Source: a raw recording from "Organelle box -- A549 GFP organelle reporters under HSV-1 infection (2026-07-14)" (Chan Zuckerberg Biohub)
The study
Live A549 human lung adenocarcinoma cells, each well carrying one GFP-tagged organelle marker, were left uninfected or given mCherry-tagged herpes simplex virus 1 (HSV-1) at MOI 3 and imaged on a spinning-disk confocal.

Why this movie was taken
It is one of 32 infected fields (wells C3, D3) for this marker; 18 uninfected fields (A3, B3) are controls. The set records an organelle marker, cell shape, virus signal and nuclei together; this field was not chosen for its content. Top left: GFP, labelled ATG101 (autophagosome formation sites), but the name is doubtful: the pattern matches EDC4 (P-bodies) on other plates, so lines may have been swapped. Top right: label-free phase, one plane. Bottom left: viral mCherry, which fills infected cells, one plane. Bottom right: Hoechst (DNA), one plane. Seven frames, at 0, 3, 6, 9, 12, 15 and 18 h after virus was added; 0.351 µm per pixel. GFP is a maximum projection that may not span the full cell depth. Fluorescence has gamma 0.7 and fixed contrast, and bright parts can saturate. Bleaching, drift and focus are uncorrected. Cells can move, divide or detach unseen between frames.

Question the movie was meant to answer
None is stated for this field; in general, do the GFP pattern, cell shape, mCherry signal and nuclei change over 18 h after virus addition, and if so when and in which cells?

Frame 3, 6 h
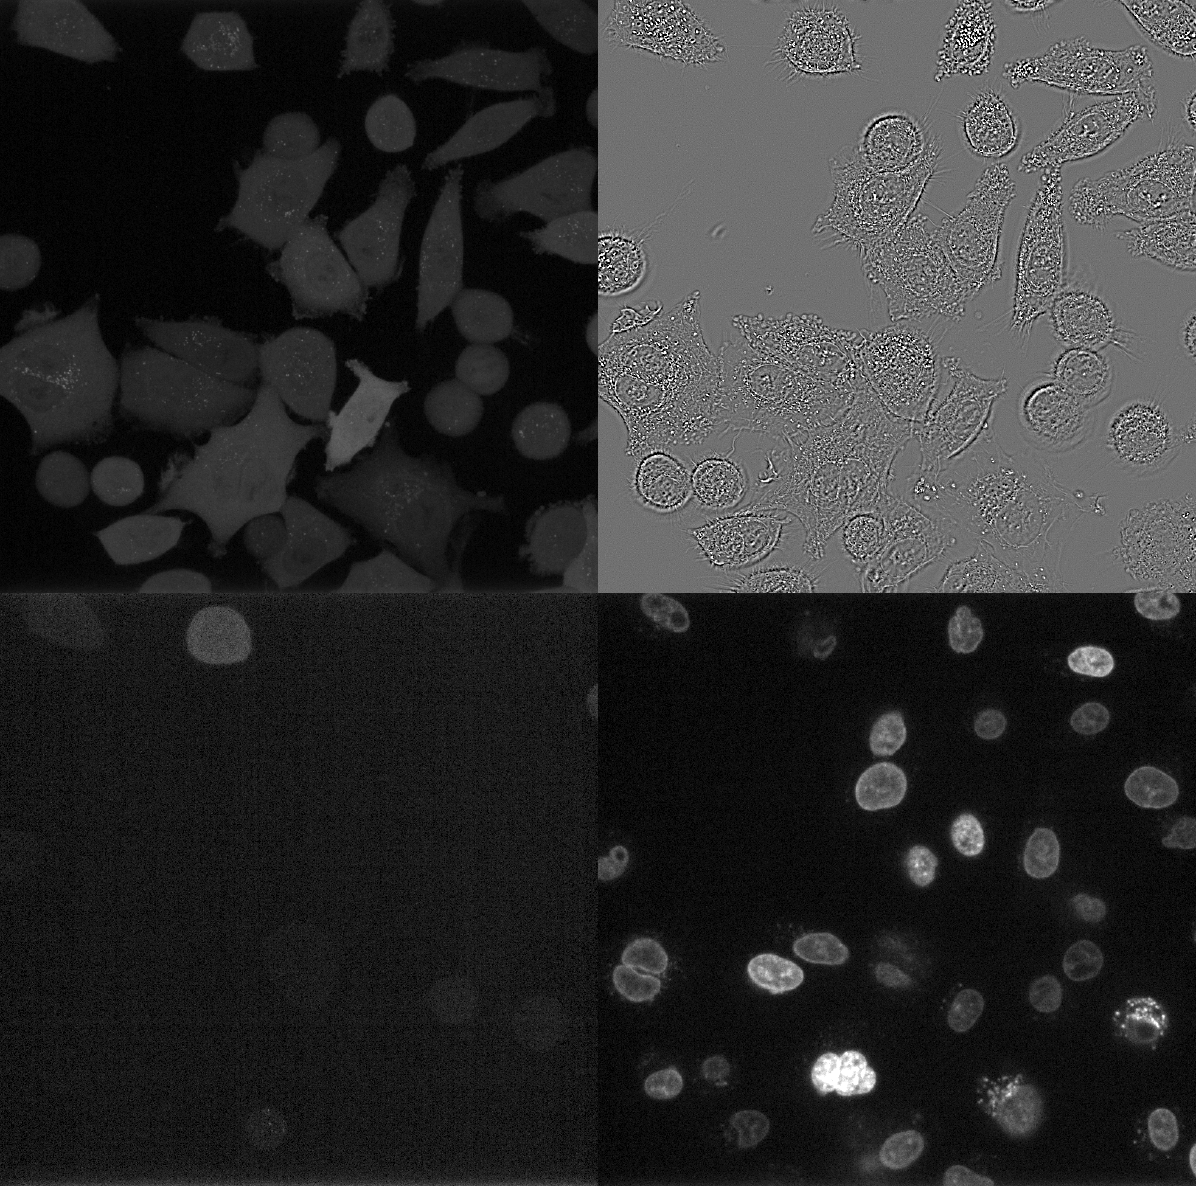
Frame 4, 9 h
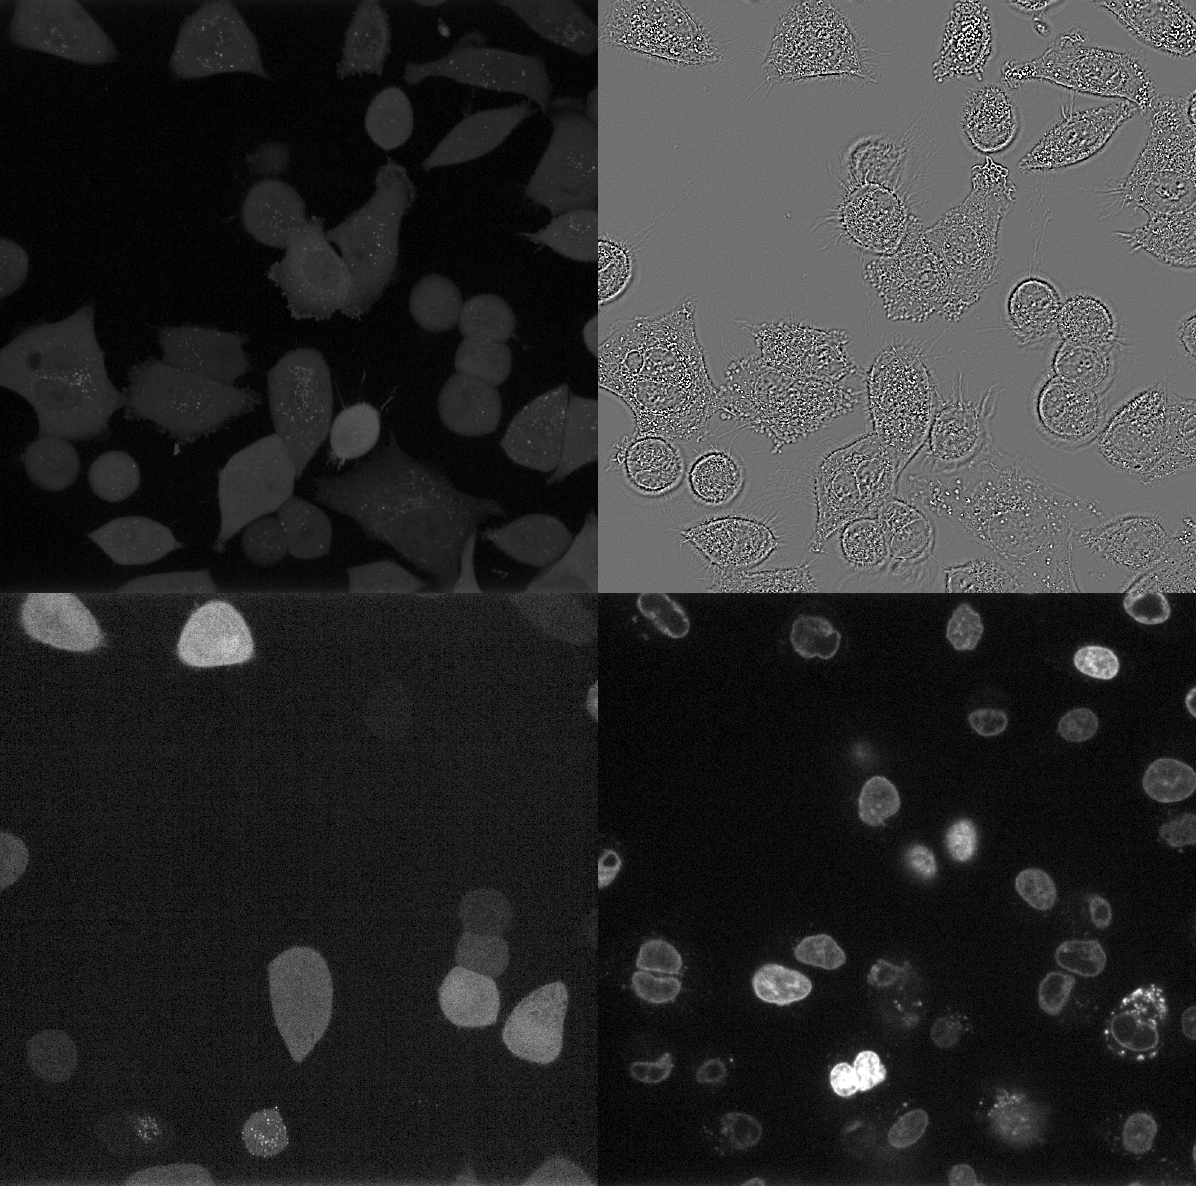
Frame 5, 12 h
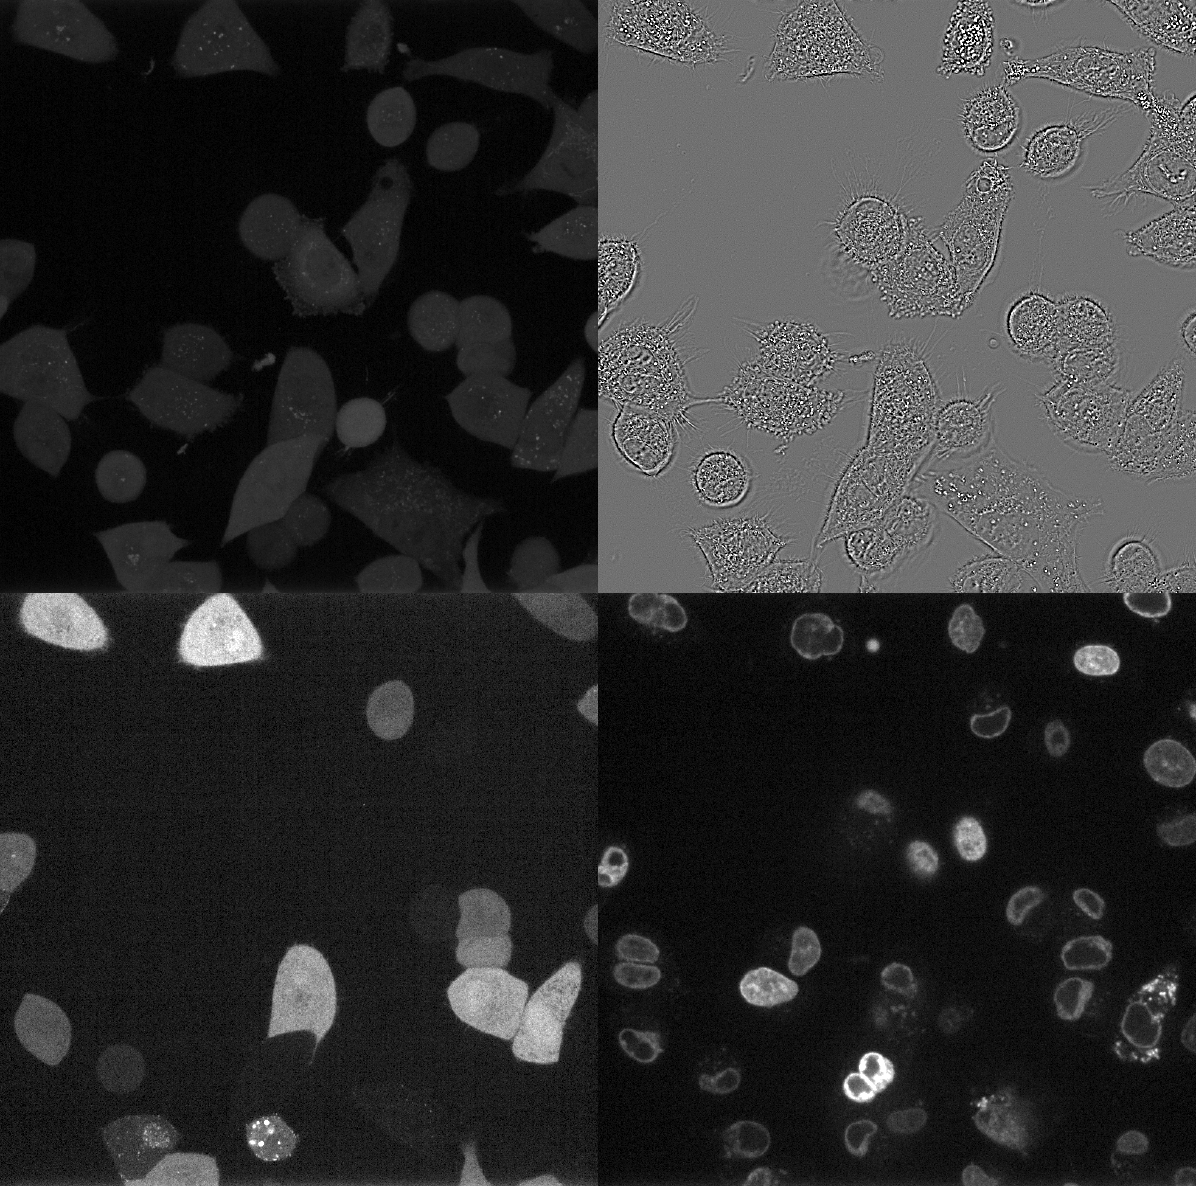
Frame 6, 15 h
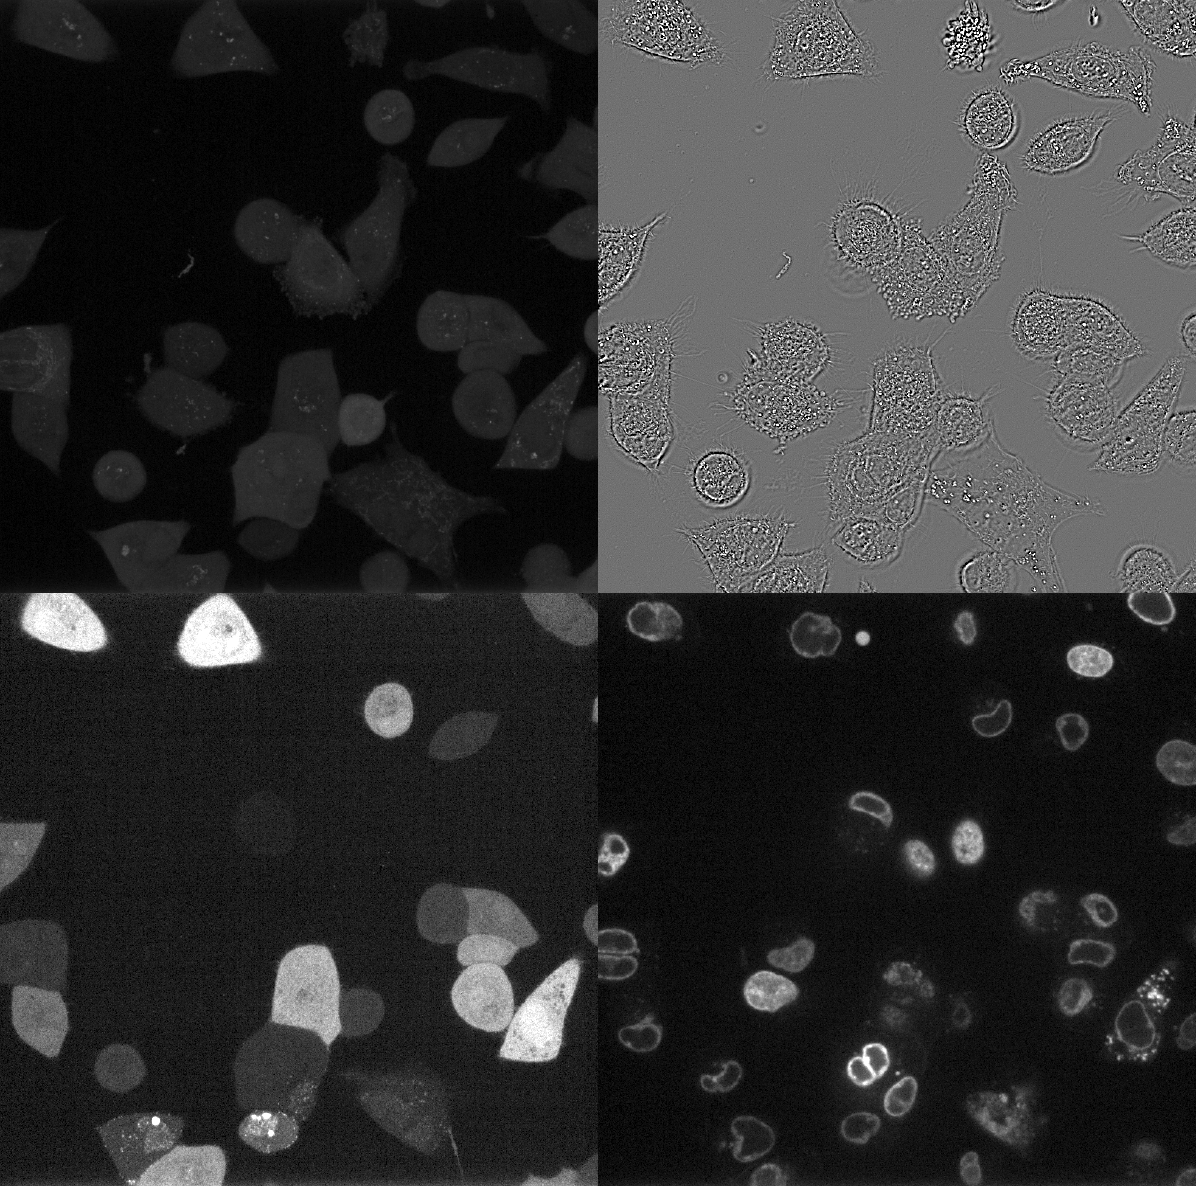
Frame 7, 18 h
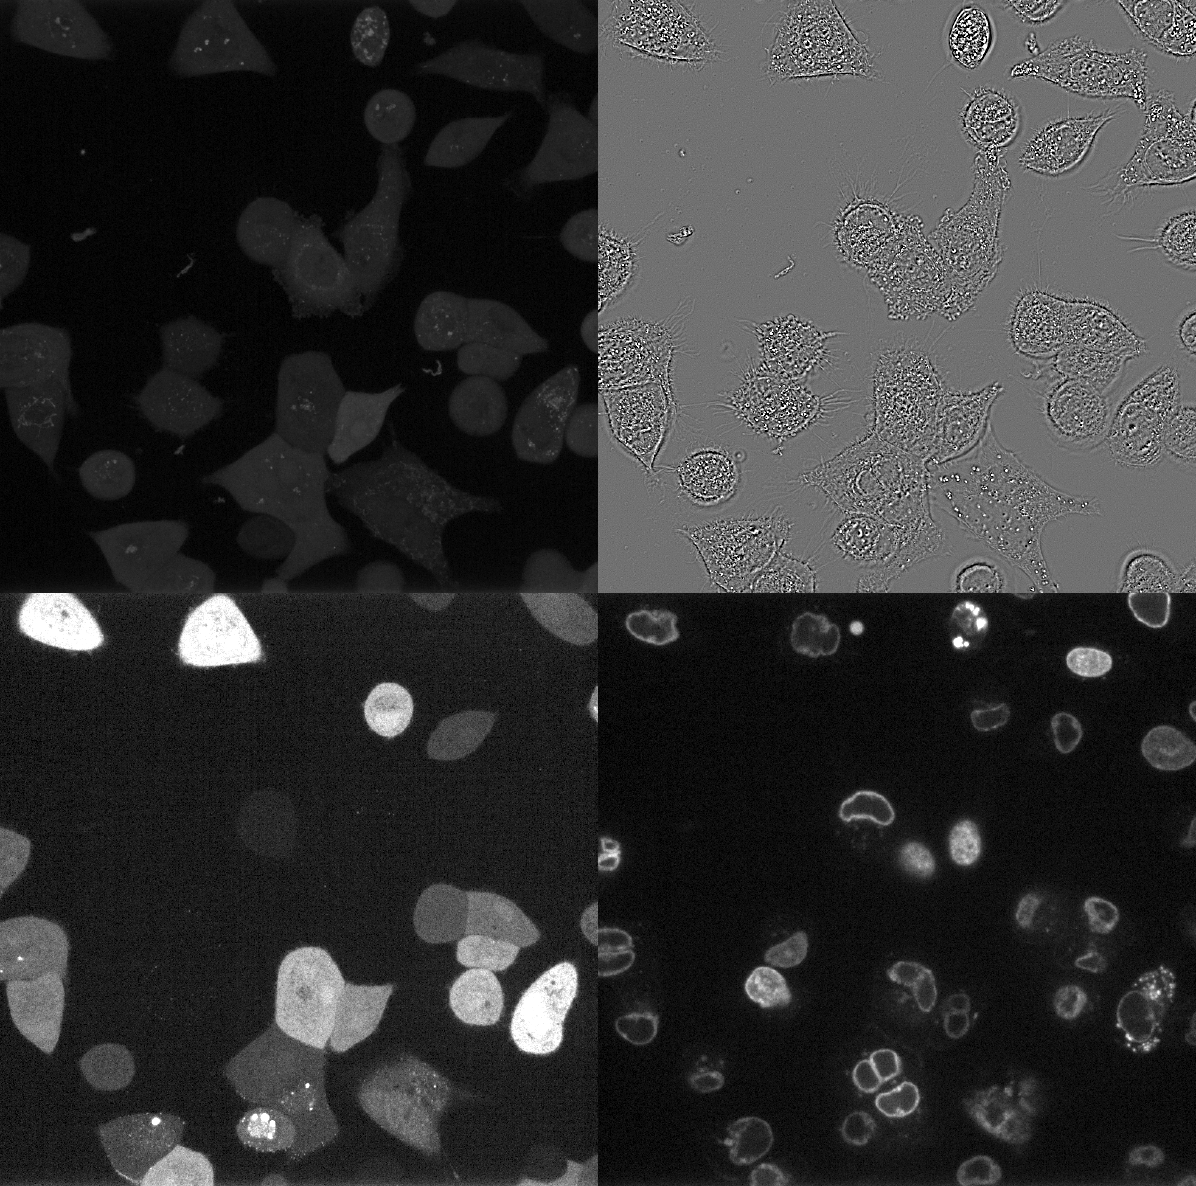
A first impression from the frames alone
The punctate GFP marker forms threads and a beaded perinuclear ring after virus exposure. Frames: a thread-like network appears near the teardrop cell's nucleus at 9 h, and threads or rings appear in further cells at 15-18 h, while the uninfected fields examined keep mostly separate dots. Established: neither compact P-bodies nor isolated autophagosome initiation sites normally appear as continuous perinuclear networks. Inference: the tagged protein may be recruited to ER, nuclear-envelope-linked membrane, collapsed cytoskeleton or a viral assembly region; a swapped cell line is an alternative. It may be a previously uncharacterised redistribution.

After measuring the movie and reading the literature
Cell marker briefly forms threads after herpes infection
In a minority of herpes-infected lung cells (about 11 cells seen across four fields), a green-tagged protein that normally sits in scattered dots appears as a branching network of threads beside or around the nucleus, often about when the virus's own signal first shows and often gone or clumped three hours later; none of the sampled uninfected cells showed it.

Uninfected A549 cells of this line show diffuse GFP plus scattered dots. Does infection turn dots into threads? In a minority of infected cells, yes, for a short time; what the threads are is untested.

In the main movie the teardrop cell has dots at 6 h, a branched network beside its nucleus at 9 h, and clumps from 12 h. The binucleate cell has a filamentous crescent at 15 h, mostly gone at 18 h. The cell below carries an angular ring at 18 h. The large lower-right cell slowly gains a fine reticulum that I could grade only as possible. The first three are 1.7-2.1 times the cell median and unsaturated; mCherry does not share the pattern, and Hoechst overlaps weakly in two cells without a network.

Automatic detectors failed, so I scored shuffled crops. Among the most textured windows, threads were definite in 13 of 65 mCherry-positive ones, 0 of 79 mCherry-negative ones from infected wells, and 0 of 72 uninfected ones. Because that selection favours threads, I then took random nuclei: 5 of 110 mCherry-positive, 0 of 36 mCherry-negative, 0 of 70 uninfected, p = 0.06. Clumps were commoner, 17 of 110. Threads are therefore infrequent at any moment. By position, about 11 cells had definite threads, in all four infected fields opened (two wells) and in neither of two uninfected fields. Crops repeat cells, and I was not naive to the fields.

In 5 of 8 followed cells threads appear in the first clearly mCherry-positive frame; in 4 of 7 they are lost or clumped 3 h later. The exceptions make this a tendency.

The ring meets the Hoechst rim on one side only and probably encloses a second lobe outside the Hoechst plane. Nuclear-envelope recruitment is unsupported. GFP is a size-reduced maximum projection; it could join dots at different depths and may explain some possible cases, but less easily the branched lines, which crowded uninfected cells lack.

My reading is brief placement on a juxtanuclear tubular membrane. The nearest paper opened, PMC7948757, reports organelles gathering around the Golgi at the early-to-late HSV-1 transition and later Golgi fragmentation. Left as new is the dot-to-thread switch of this marker. Cytoskeletal bundles remain a rival.

The protein is unidentified. A3 contains stray cells with large dots and GFP-poor nuclei (0.56-0.68, bulk about 0.9), so lines are mixed. An LC3B identity would be less surprising, though GFP-LC3B in HSV-1 was described as puncta. There is no source paper. Locus sequencing, then imaging every 15 minutes with Golgi, mitochondrial and tubulin markers, would decide.

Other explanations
1) Projection or display merging separate dots: about 8%. GFP is a maximum projection, reduced in size, so dots at different depths can line up, and rounded cells stack more. Against: side branches and continuous lines; uninfected crowded dot clusters were not scored as threads; flat and elongated cells show threads. For: several 'possible' cells, including lower-right, could be merged dots.
2) Bleed-through: under 3%. mCherry is diffuse and stays or rises when threads vanish. The small Hoechst correlation in two cells is unexplained but carries no network.
3) Autofluorescence, e.g. stressed mitochondria: about 8%; no channel excludes it.
4) Collapsed cytoskeleton carrying the protein: about 20%. PMC7948757 reports microtubule bundles around the juxtanuclear region. Straight strands in the elongated D_3_3 cell and the C_3_5 cell fit; convoluted teardrop and D_3_0 networks fit less.
5) Mixed or swapped line: changes what the protein is. Mixing is seen: a few A3 cells with large bright dots and GFP-poor nuclei (ratio 0.56-0.68; bulk about 0.85-0.92; two similar low values in D_3_0 at 0 h) and one very bright B3 cell. The stray cells look more like EDC4 than the bulk does (inference; projection inflates the ratio). Followed thread cells mostly had ordinary dots before.
6) The line is LC3B, on Golgi-related membrane (CASM/STING): about 20%, overlapping the main reading.
7) Nuclear-envelope recruitment: about 5%; the ring does not trace the Hoechst rim, though GFP projection against one Hoechst plane limits this.
8) Position-based tracking over 3 h could mistake one cell for another, weakening timing but not the threads.

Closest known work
NEAREST: PMC7948757 (opened, passages): HSV-1 timestamp reporter, fibroblasts. Organelles and microtubules rearrange around the Golgi at the early-to-late transition, mitochondria interlace with assembly sites, then the Golgi fragments. Same: juxtanuclear reorganisation then breakdown, tied to viral stage. Left as new: a dot-to-thread-to-clump switch of this (unidentified) marker; no ATG101, EDC4 or LC3 there in the passages read.
PMC12294389 (opened, passages): GFP-LC3B in HSV-1-infected cells forms cytoplasmic puncta; no threads in the passages read.
PMC9417302 (opened, passages): HSV-1 stimulates LC3 lipidation; cGAMP drives STING to perinuclear ERGIC, ULK-independent. Does not predict ATG101 recruitment.
PMC11535212 (opened, passages): LC3 on trans-Golgi under Golgi stress, independent of ULK1/FIP200; no virus.
PMC6418312 (opened, passages): HCMV juxtanuclear ring with LC3 vesicles, at days.
PMC9327678 (opened, passages): vhs-GFP juxtanuclear clusters next to the Golgi.
PMC13086666, PMC2882321 (abstracts in search only): chemically induced tubular LC3; ICP0 dismantles microtubules.

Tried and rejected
Automatic thread detectors failed to separate conditions: cell edges, merged dots, noise and a stray cell's protrusions dominated; in a check uninfected B3 at 18 h scored 110 per 1e5 px, overlapping infected fields (20-302). They served only to propose windows. A check returned nothing and was replaced by a check. The unselected per-nucleus test gave only borderline enrichment; nucleus-centred crops can cut off threads. Scoring was by one reader who had already seen the fields, so some named cells may have been recognised despite shuffling. The radial profile was contaminated by a neighbour. One other infected and most control fields stayed closed because of the five-movie limit.

